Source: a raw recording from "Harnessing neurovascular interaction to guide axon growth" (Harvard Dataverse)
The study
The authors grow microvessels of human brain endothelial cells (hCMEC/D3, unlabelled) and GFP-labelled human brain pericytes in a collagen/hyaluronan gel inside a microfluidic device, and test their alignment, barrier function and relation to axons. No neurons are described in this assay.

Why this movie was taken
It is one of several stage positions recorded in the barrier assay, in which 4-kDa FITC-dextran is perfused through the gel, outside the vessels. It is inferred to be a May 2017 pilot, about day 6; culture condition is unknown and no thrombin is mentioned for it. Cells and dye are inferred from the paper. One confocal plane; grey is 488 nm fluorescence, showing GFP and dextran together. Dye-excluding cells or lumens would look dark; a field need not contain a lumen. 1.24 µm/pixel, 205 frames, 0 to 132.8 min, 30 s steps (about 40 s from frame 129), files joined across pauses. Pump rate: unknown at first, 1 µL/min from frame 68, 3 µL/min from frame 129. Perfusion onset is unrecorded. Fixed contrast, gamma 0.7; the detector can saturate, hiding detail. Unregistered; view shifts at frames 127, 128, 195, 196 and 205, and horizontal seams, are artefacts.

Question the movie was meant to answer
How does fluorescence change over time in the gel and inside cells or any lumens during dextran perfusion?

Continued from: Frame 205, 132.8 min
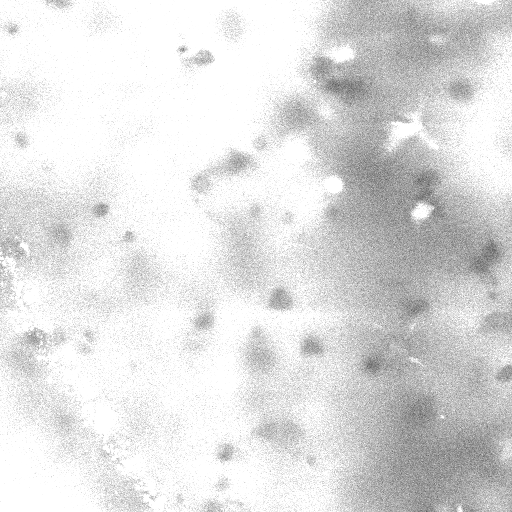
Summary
Human brain endothelial cells and pericytes share a collagen/hyaluronan gel. Small dextran should spread through the matrix, while intact membranes, and sealed vessels if present, should hold it back. At 0.0 min the gel is dark and compact or branched cells, presumably GFP pericytes, stand out. Dextran rises faintly from about 4 min and steeply by 9.1 min on one side, graded from its far margin, and later and less on the other, revealing unlabelled, probably endothelial, bodies by 13.7 min. By 35.2 min about half of the first-filled side is saturated; the branched-pericyte side loads slowly. The recorded pump changes fall in pauses of about 5 min (at the 43.6 min label) and 9 min (at 83.3 min), and neither speeds loading. Fixed dye-poor bands persist. Loading accelerates several-fold from about 118.5 to 121 min, also at other positions in the device, as a likely bubble moves and clears by 121.7 min; measurable areas are nearly steady by 132.1 min. Pericytes fade mainly through lost contrast; I saw no clear migration. Jumps at 35.8, 82.0, 126.3 and 132.8 min show other depths; the views at 82.0 and 132.8 min contain the same cells. Label times average unequal intervals and hide pauses, so rates are approximate.

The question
The movie answers this partly. In the gel, fluorescence rises early and unevenly, then slowly, then briefly fast: compare 0.0, 43.0, 83.3 and 121.1 min, then the near-steady view at 132.1 min. Saturation hides the later course on the first-filled side. Many unlabelled bodies stay darker than their surroundings, as at 83.3 and 121.7 min and in the less clipped view at 132.8 min, consistent with membrane exclusion. Their interiors pale somewhat. In the angular body, the best measured one, the interior stays at about 0.56 of the dye beside it from 13.7 min until clipping sets in near 80 min, which out-of-focus dextran explains better than progressive uptake; slow uptake in other bodies is not excluded. Inside pericytes, GFP and dextran cannot be separated. No lumen is resolved, so the movie says nothing about lumen filling or endothelial permeability.

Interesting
1. Dye-poor bands stay in place while the gel loads on both sides (43.0 to 121.7 min), and between 43 and 81 min the main band holds near 0.58 of the dye on its slower-filling side. Slow diffusion should have closed that gap, so optical shadow, a sloping gel interface or excluded volume is likelier. I am sure they persist, unsure why. Photobleaching recovery inside and outside them, with z-stacks and matrix imaging, would separate restricted transport from shadow.

2. Unlabelled bodies lie beside some bright cells: the lobed body against a rounded pericyte, and the angular body, which curves around a bright cell when both are seen at one depth (126.3 min). This could be early pericyte–endothelial association. Confidence is low, because overlap in depth or chance could produce it. Endothelial and basement-membrane staining in z-stacks, compared with randomised cell positions, would test it.

3. Pericytes differ in shape at 0.0 min: branched cells cluster along one side, while several elsewhere are compact. Depth matters too, since faint rings at the start prove to be cells at other depths, one with long processes (82.0 min). Local stiffness, adhesion or cell health could differ. The shapes are clear, but the regional pattern is uncertain from one field. Several fields with viability dye, actin staining and local stiffness measurements would test it.

